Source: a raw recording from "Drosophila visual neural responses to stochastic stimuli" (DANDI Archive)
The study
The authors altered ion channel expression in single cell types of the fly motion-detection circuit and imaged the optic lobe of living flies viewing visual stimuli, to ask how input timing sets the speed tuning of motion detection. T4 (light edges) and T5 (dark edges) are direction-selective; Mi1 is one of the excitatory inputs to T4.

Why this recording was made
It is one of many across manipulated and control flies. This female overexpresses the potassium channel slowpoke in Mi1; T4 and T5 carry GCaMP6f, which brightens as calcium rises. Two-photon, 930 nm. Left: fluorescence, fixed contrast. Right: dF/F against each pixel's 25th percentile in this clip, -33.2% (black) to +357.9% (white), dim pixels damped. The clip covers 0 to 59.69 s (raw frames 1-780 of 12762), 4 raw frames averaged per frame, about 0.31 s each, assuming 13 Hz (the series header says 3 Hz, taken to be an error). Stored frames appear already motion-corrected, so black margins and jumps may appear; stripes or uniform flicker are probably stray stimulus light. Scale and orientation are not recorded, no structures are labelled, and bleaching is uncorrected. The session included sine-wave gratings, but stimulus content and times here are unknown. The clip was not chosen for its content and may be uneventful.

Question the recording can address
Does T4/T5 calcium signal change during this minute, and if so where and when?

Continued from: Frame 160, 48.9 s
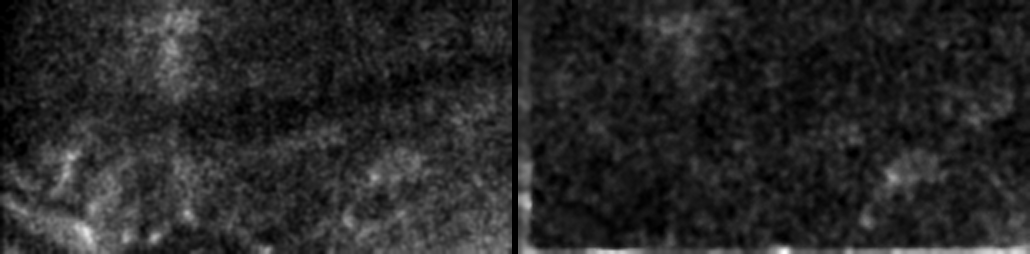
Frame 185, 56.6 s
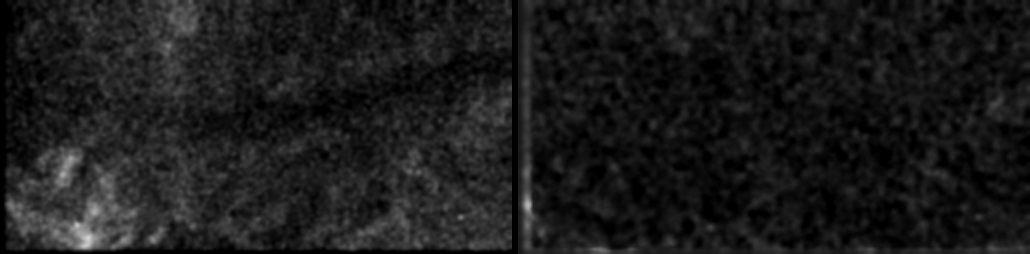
T4 and/or T5 neurons give one more weak, patchy response, then settle back toward resting calcium. At 49.2 to 49.8 s the arched process below the band reaches its peak together with the far-end strip and a faint line along the gap's lower border. The patch above the gap is still active at 49.2 s but near rest by 50.5 s. The sites brighten at about the same time, with no clear direction of travel, so this is not another sweep.

The arched process then fades slowly: still clear at 50.2 s, it is a thin oblique trace by 52.9 s and almost gone at 54.2 s. That is slow for GCaMP6f decay alone. The same zone also lingered for seconds after the second sweep, again as the uniform glow faded, so weak continuing drive, perhaps from darkening, is more likely than a chance drift through focus, although changes in the strands' shape mean focus may contribute.

A small far-end site next to the gap stays on, fluctuating, from 49.5 s to about 56.0 s and is nearly gone by 56.6 s. A few neurites there are probably intermittently active. Whether the screen is blank or showing non-preferred motion remains unknown.

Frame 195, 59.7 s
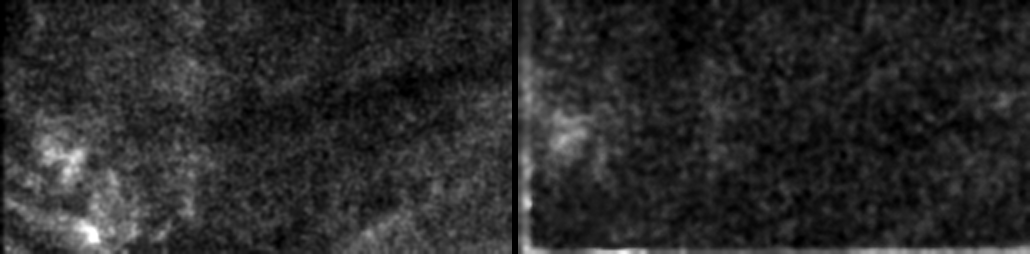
T4 and/or T5 neurons become active again at the end of the clip, in patches that step weakly toward the strands. Weak calcium signals appear above the dark gap at 57.2 to 57.5 s and on both sides of it by 58.2 s. At 58.5 s a cluster above the gap's strand-side end and a patch across it both lie nearer the strands than the sites of 58.2 s. The cluster also brightens in raw fluorescence while the strands stay nearly in place, so real calcium entry is likely, on top of a uniform glow that rises from about 57 s. The cluster holds through 59.1 s and is near rest by 59.7 s, which fits brief drive to a few neighbouring columns.

At 59.7 s, signal rises along the strands' upper edge. Tissue position hardly changes, and both this pattern and the cluster closely resemble those at 10.2 to 11.1 s, so the same stimulus has probably come round again after about 49 s.

Over the minute, calcium clearly changes: two sweeps ran toward the far end, then two strandward, separated by quieter periods in the strip. Alternative motion directions probably explain this, but slowpoke's effect cannot be judged from one fly.

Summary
T4 and T5 report motion direction, and their axons carry that signal into direction-tuned lobula plate layers. GCaMP6f shows their calcium here, but not which type or compartment is active. From other work, Mi1 excites T4, so extra slowpoke there could alter response timing.

The neurons begin near rest, apart from a weak arched patch at about 1 s. Patches respond on both sides of the dark gap from 9.2 s. Activity then sweeps from the strands toward the far end at 11.4 to 13.8 s, and again at 23.4 to 25.5 s. Two sweeps travel strandward along a band nearer the gap, at 32.0 to 34.8 s and 44.3 to 46.8 s. Each site on the path is active for roughly 0.6 to 0.9 s, probably as a moving pattern drives neighbouring retinotopic columns in turn. Between sweeps, neurites above the gap and at the far edge often stay active. Weaker activity lingers below the gap to about 29 s and again at 48.6 to 53 s. At 57 to 59.7 s the pattern of 9 to 11 s returns.

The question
Yes: T4/T5 calcium changes strongly, and the movie shows when and where. Peak dF/F in the four sweeps is roughly 330 to 350%, against near rest at 4 to 8, 30 to 31.5 and 55 to 56.5 s. The strands shift by only a few pixels while responses cross nearly the whole strip, so tissue movement cannot produce the sweeps. Two genetic-control flies and a second Mi1-slowpoke fly show four sweeps at nearly the same times, also two one way and then two reversed. A shared visual stimulus therefore probably drives them, and slowpoke in Mi1 is not needed for them. A uniform glow, present even in the dark gap, rises around the first and third sweeps and falls around or after the second and fourth. If it is stray stimulus light, the sweeps may be light edges (T4) alternating with dark edges (T5); comparable recordings use such edges to separate the two types (PMC10522332). This is an inference: layers and cell types are unlabelled, and slowpoke's effect on timing cannot be judged from one clip.

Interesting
1. Opposite sweeps use different, parallel bands. Both strandward sweeps lie about half as far from the gap as both earlier sweeps. I am confident of the offset, since it repeats; that the bands are lobula plate layers with opposite preferences is likely but unproven. In other work, T4/T5 terminals for the four cardinal directions occupy separate layers (PMC5047565). Known opposite edges with a layer marker would test it.

2. A few neurites above the gap and at the far edge stay active for seconds, about 14 to 20 s and 34 to 43 s, while the glow is high, and fall silent at 29 to 31 s and 51 to 56 s. Their signal exceeds the glow, so they may receive sustained drive from a bright screen. In other work Mi1 keeps a calcium plateau during light (PMC13211874), but the link is a guess. Steady bright and dark screens, with T4-only GCaMP, would test it.

3. An arched zone below the gap responds slowly at about 1 s, 25 to 29 s and 48.6 to 53 s, the last two as the glow fades. Its return to one place argues against chance focus drift; confidence is moderate. Repeated darkening with a calcium-insensitive reference fluorophore would distinguish a slow response from refocusing.

